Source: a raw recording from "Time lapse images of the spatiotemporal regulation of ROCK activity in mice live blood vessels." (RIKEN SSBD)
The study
Subcutaneous arterioles of living mice were imaged by two-photon microscopy before and after focal laser ablation, used as a model of vasospasm. Mice expressed a FRET biosensor for ROCK, ERK or PKA, or a calcium sensor in smooth muscle; some received drugs or PBS.

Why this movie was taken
One of several ERK-sensor ablation recordings; no drug is listed. Top: grey, total sensor fluorescence (structure, not activity); blue, second-harmonic signal of collagen or striated muscle (inferred). Bottom: FRET/CFP ratio relative to baseline, blue 0.8, green 1.05, red 1.3 (higher = more ERK activity), dimmed where signal is weak, grey where saturated. Channel identities are inferred. One optical plane, 145 x 36 µm, 0.284 µm/pixel; 38 frames, 5.01 s apart, 0-186 s. Frames 1-10 are baseline; 11-13 are black (no images). Ablation is inferred to fall in this pause, at an unrecorded moment; imaging resumes at frame 14 (65 s). Spatially smoothed, with no motion or focus correction. The sensor is not specific to smooth muscle. The ratio is uncalibrated, can drift or shift with focus, and is unreliable in burned tissue and flowing blood. Oblique streaks in the lumen are probably moving blood cells.

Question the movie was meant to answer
Do vessel shape and the ERK sensor ratio differ before and after focal laser ablation, and if so where and when?

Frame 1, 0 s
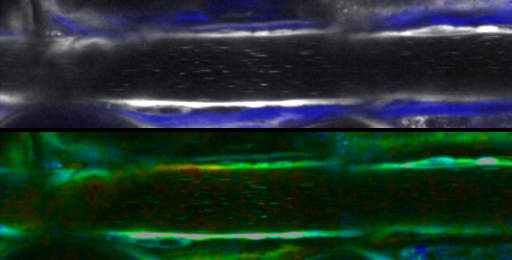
The arteriole is open, perfused and at rest. It is cut lengthwise, so its wall appears as two thin bright bands around a lumen roughly 18 µm wide, and short streaks in the lumen are probably blood cells moved by flow during the scan. In arterioles generally, endothelium lines the lumen and one or two layers of smooth muscle wrap around it, setting diameter and so resistance. The sensor is not cell-type specific and the two layers are not separable here. Second-harmonic signal outside the wall is probably adventitial collagen, and the large dark rounded profiles below it may be fat cells.

Smooth muscle contracts when calcium activates myosin light-chain kinase, while ROCK sustains force by inhibiting myosin phosphatase. ERK responds more to growth factors, stretch and injury, and its part in contraction is less direct. The ablation will test whether focal injury narrows the vessel and changes ERK activity, and whether any change stays local.

For now the walls run nearly parallel, with no focal constriction. Most readable wall sits near the baseline ratio, but one stretch of the upper wall reads higher; a single frame cannot separate real ERK activity from noise or focus. Much of the lower wall is saturated, so its ERK state is unreadable.

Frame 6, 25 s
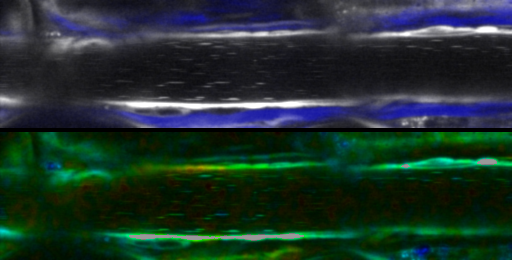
The arteriole holds a steady resting tone through these 25 s. Its lumen stays about 18 µm wide, and the walls show no travelling constriction or rhythmic narrowing (vasomotion) beyond shifts of a pixel or so. Smooth muscle force is therefore balancing blood pressure, probably through steady calcium entry and partial inhibition of myosin phosphatase, neither of which is measured here. Flow continues, since the streaks in the lumen are rearranged in every frame. Because they carry sensor fluorescence, they are probably sensor-expressing platelets or other blood cells.

The stretch of upper wall with the higher ratio keeps its place and extent in every frame, so random noise no longer explains it. Its cells may have stably higher ERK activity, but a fixed optical bias in this dimmer part of the wall would look the same. No readable wall segment shows a sustained rise or fall, so this pattern is the reference for judging the response to ablation.

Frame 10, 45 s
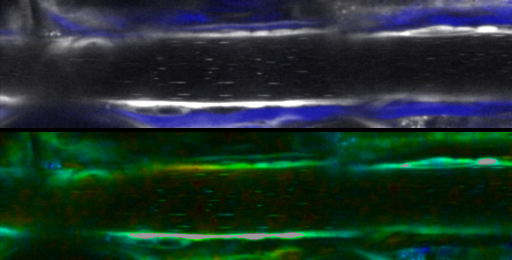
The arteriole did not visibly change, and this is the last view before the pause in which ablation is inferred to fall. The smooth muscle still holds a steady diameter: both walls stay within about a pixel of their earlier position, with no local narrowing. Blood is still flowing, because the streaks in the lumen form a new pattern in every frame.

The higher-ratio stretch of upper wall persists, and its small changes in hue and extent are no larger than the frame-to-frame flicker. The other readable wall segments also hold their levels, so ERK activity shows no spontaneous trend here.

The baseline therefore covers 45 s of stable calibre and ratio. A clear, sustained departure after the pause would be hard to put down to ongoing vasomotion, although slow oscillations lasting a minute or more are not excluded. ERK usually responds to stimuli over minutes, so a wall contraction driven by calcium and ROCK could well appear before any ERK change.

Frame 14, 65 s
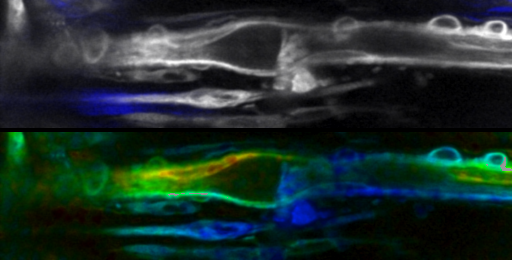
The arteriole has been injured and has narrowed, unevenly, during the unseen pause. A bright mass now spans the lumen with a sharp edge and spills past the lower wall; this is probably the ablation site, filled with burned wall material, a platelet plug or both. Beside it a pocket of lumen stays about 12-13 µm wide, but the walls converge on its far side, and the segment beyond the mass is also narrower than the original 18 µm. The moving-cell streaks are gone, so flow has probably stopped or nearly so. Calcium- and ROCK-driven smooth muscle contraction is the likely cause, although collapse after pressure loss could contribute. A flat cell beneath the lower wall, probably the one lying there at rest, has moved inward with it, so the wall itself has shortened inward. Rounded cells bulging from the outer wall fit shortening muscle or injury blebbing.

The ratio is low around the mass and along the adjoining lower wall, where acceptor bleaching could mimic ERK loss. The upper wall beside the pocket reads high, but it was already partly high, and altered collagen and newly visible spindle cells show that the plane or tissue shifted. ERK activation is therefore unproven.

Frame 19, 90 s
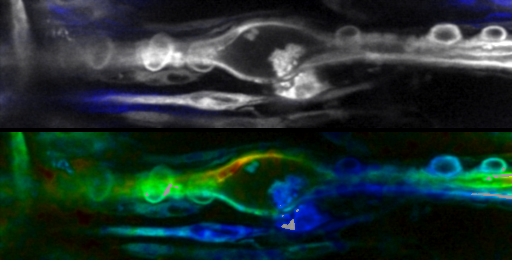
The arteriole clamps down on both sides of the injury while the segment between stays open. Beyond the mass the walls draw together from roughly 9 to 5 µm, fastest in the first 10 s but still closing at 90 s, and on the other side the lumen is almost lost. The pocket instead rounds into a closed oval, widening to about 14-15 µm by 80 s and then easing slightly. Passive collapse should have emptied the pocket too, so this pattern favours active contraction of the flanking smooth muscle, probably driven by calcium and ROCK. The injured wall may be unable to contract, and blood squeezed in from the flanks could distend it.

The mass retracts by 75 s into a lobed clump held at the lower wall, which fits a compacting platelet plug better than burned wall alone. A small body in the pocket barely moves after 70 s, supporting stopped flow.

The high upper-wall ratio and low ratio around the injury persist, with the outer clump at the bottom of the readable range. In the clamping opposite flank the ratio slips by about 7% along the vessel axis and in one rounded outer cell. Falling ERK activity is possible, but folding walls and altered cell overlap could do the same, so the constriction has no clear ERK counterpart.

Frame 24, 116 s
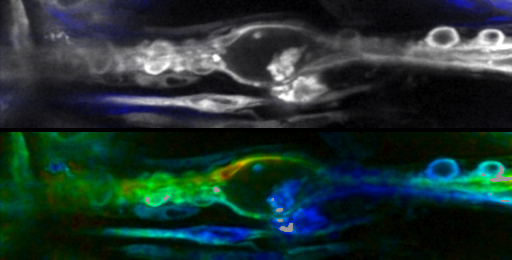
The arteriole keeps tightening on the far side of the injury, where the opposite flank's walls close from about 5 µm to near contact by 111-116 s, while the other flank stays clamped. The pocket between remains open at 13-14 µm. Continued closure over tens of seconds fits sustained smooth muscle force, with ROCK restraining myosin phosphatase a likely but unmeasured contributor.

The main change comes late, in the narrowed flank next to the pocket. From 111 s this segment turns granular, and by 116 s small bright bodies line it up to the pocket's mouth, where one is intense enough to saturate the sensor. They are probably platelets or other blood cells pushed into the near-closed lumen. The pocket widens by about 1 µm in the same frame, as if pressure were beginning to return. Wall blebbing or a focus shift is possible, and no flow streaks have returned. The clump stays held at the lower wall.

In the opposite flank the lower wall stays low, near the bottom of the readable range beside the injury, with no clear further fall, so this second phase of closure also lacks an ERK counterpart. The high upper-wall stretch persists without spreading and covers somewhat less wall.

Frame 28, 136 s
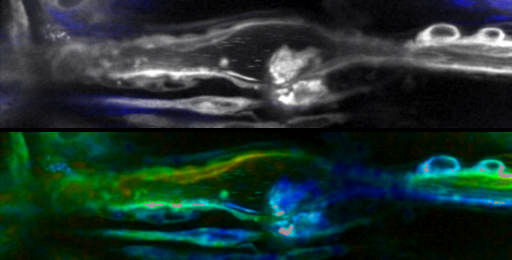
The arteriole is reopening and blood is moving again. At 121 s cells first stream through the pocket from the granular flank's mouth, in long streaks. By 126 s these are short dashes, probably meaning faster flow, and the flank opens to about 7 µm by 136 s, well short of its original 18 µm. The pocket swells to about 16 µm and the opposite flank also begins to widen on both sides of its neck, while the neck itself stays shut. Muscle force is probably falling while returning pressure pushes the wall out, and the opposite flank's rounded outer cells flatten toward the wall as it eases.

The granular flank's bulges smooth into a continuous lower wall, so some of what I read as trapped blood cells was probably buckled wall. The saturated body at the mouth dims but holds its place in the flow, so it is probably tethered. The clump's luminal part grows after 126 s, fitting platelets delivered by renewed flow.

The high-ratio upper wall now lies along the reopened flank without getting higher. Outside the wall, however, a slow rise begins: the outer clump climbs from about 0.83 to 0.88 and the spindle cell beneath the wall from 0.85 to 0.88. The spindle cell had been flat until 116 s, so its rise starts about when flow returns. The clump had sat at the bottom of the readable range, so its own onset could be earlier.

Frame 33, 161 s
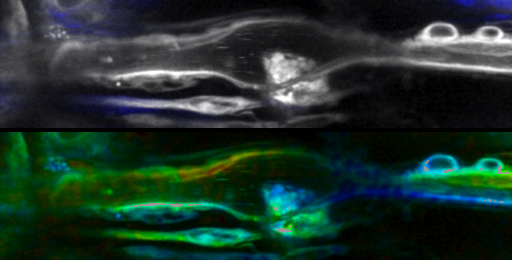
The first flank stops widening while the opposite flank opens beyond its neck, and returning flow reshapes the plug. The first flank holds at about 7 µm after 141 s, so its muscle keeps substantial tone instead of relaxing fully. Beyond the neck, folds in the lumen pull apart by 141 s and short flow dashes appear, so some blood gets through; by 161 s this segment has partly infolded again, from renewed tone, falling pressure or a shifting plane. The neck stays narrow, and the pocket has swollen to nearly 17 µm.

The plug's luminal part grows to 146 s, then loses about a third of its section by 151 s, probably shed by shear or pulled down by compaction. By 161 s it has slightly rebuilt as a granular mass leaning toward the first flank, as if platelets were being added from there. The tethered body fades gradually in place and leaves a faint smudge, which fits dispersal or leaving the plane better than abrupt detachment.

The ratio keeps climbing, to about 0.99 in the outer clump and 0.96 in the spindle cell, whose shape and brightness hold steady. ERK activation would explain this, but cell turnover within the clump, recovery from bleaching or a focus shift could also contribute. The high upper wall changes little beyond its flicker, and the neck stays low.

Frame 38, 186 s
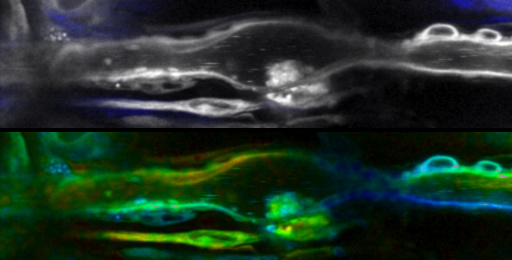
The plug keeps turning over as flow persists, and the ERK-sensor rise around the injury strengthens. Its luminal part swells again by 166-171 s, drops sharply by 176 s and then shrinks more slowly, so shedding now outpaces platelet capture. In mouse arterioles, clots can shed fragments abruptly while growth and deformation are slower (PMC10771506). As it drops, small bodies appear along the lower wall toward the reopened flank. Clusters were already there at 171 s, before the drop, and blood entered the pocket from that side, so arriving platelets are likelier than shed fragments, fitting adhesion to activated endothelium.

Beyond the neck, the lumen opens again at 171 s, partly closes at 181 s and reopens with flow dashes at 186 s. Tone there may be fluctuating, though a shifting plane could cause the alternation. The neck remains the tightest point and low in ratio.

The spindle cell and outer clump climb steadily from near baseline to about 1.09 and 1.07. The cell keeps its shape and brightness. The plug's luminal part climbs too, reaching about baseline, and a flat profile beneath the clump ends above it, whereas the rounded cells on the opposite flank do not rise. A rise confined to the injury's surroundings favours local ERK activation. In wounded mouse epidermis ERK activation also spreads from the wound, over roughly 100 µm but at only 1.4 µm/min (PMC4337632). Fading collagen signal beneath the vessel means focus drift remains possible. This rise follows the constriction, so it is unlikely to have caused it.

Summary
Smooth muscle in the arteriole wall sets its diameter, and so its flow, by balancing contractile force against blood pressure. From 0 to 45 s the vessel held a steady lumen of about 18 µm and blood flowed. Ablation probably fell in the unseen pause. By 65 s a bright mass filled the injured segment, the lumen had narrowed unevenly and flow streaks were gone. Both flanks then clamped nearly shut, one by 90 s and the other by about 116 s, around a pocket 13-15 µm wide, which suggests active contraction next to wall that could not contract. The mass compacted into a clump, probably a platelet plug. Flow streaks returned at 121 s. One flank reopened to about 7 µm by 136-141 s and then held; the other opened beyond a tight neck from 141 s, and the pocket swelled to nearly 17 µm. The plug's luminal part then grew and shrank under renewed flow. From about 121 s the ratio rose steadily in the outer clump and in a spindle cell beneath the wall, passing baseline at about 166 s. ROCK and calcium probably drove the constriction, but neither was measured.

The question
Shape is answered clearly: compared with 0-45 s, the vessel is narrowed from 65 s on both sides of the injury, tightest at 111-116 s, and only partly recovered at 136-186 s. ERK is answered only partly. From 65 s the ratio is low around the injury, which bleaching or burned tissue could mimic; in another ablation recording of this series, plug material that arrived after the injury also read low, so low ratio in a plug need not mean ERK loss. The high upper-wall stretch resembles one seen at baseline. The clearest rise, in the spindle cell and outer clump, starts at about 121 s as flow returns, after the constriction, so it is unlikely to have caused it. Neither structure was visible at baseline, so their pre-injury ratios are unknown, and the clump began at the bottom of the readable range. The tissue or plane shifted, the pause hides the immediate response, and this is one vessel without an unablated control.

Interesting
1. The pocket stays open while its flanks clamp, and a second ablation recording shows the same pattern. Ablation may have disabled its smooth muscle, so constriction depends on living neighbours. I am moderately confident; trapped blood could also hold it open. Calcium imaging with a death dye, and volume imaging with a ROCK inhibitor, would test this.

2. The plug's luminal part enlarges and is lost repeatedly after flow returns (126-186 s), suggesting that platelet capture and shedding compete. Its changing size is clear, but platelet identity is only probable and focus may contribute. In the second recording a similar bright mass builds at the injury only after flow resumes, which supports a blood-borne origin. Labelled platelets, a plasma tracer and integrin αIIbβ3 blockade would test this.

3. The spindle cell is flat at about 0.85 until 116 s, then climbs to 1.09 by 186 s at steady brightness, while rounded cells on the opposite flank stay near or below baseline. It may be a perivascular fibroblast or other cell sensing the wound or returning blood. A cell-to-cell ERK wave like that of wounded epidermis, 1.4 µm/min (PMC4337632), would be too slow to cross the roughly 25 µm from the injury, so a diffusing signal is likelier. My confidence is low to moderate, since recovery from bleaching or a focus shift could contribute. Cell-type markers, a phosphorylation-dead sensor, and MEK or EGF receptor inhibitors would test this.

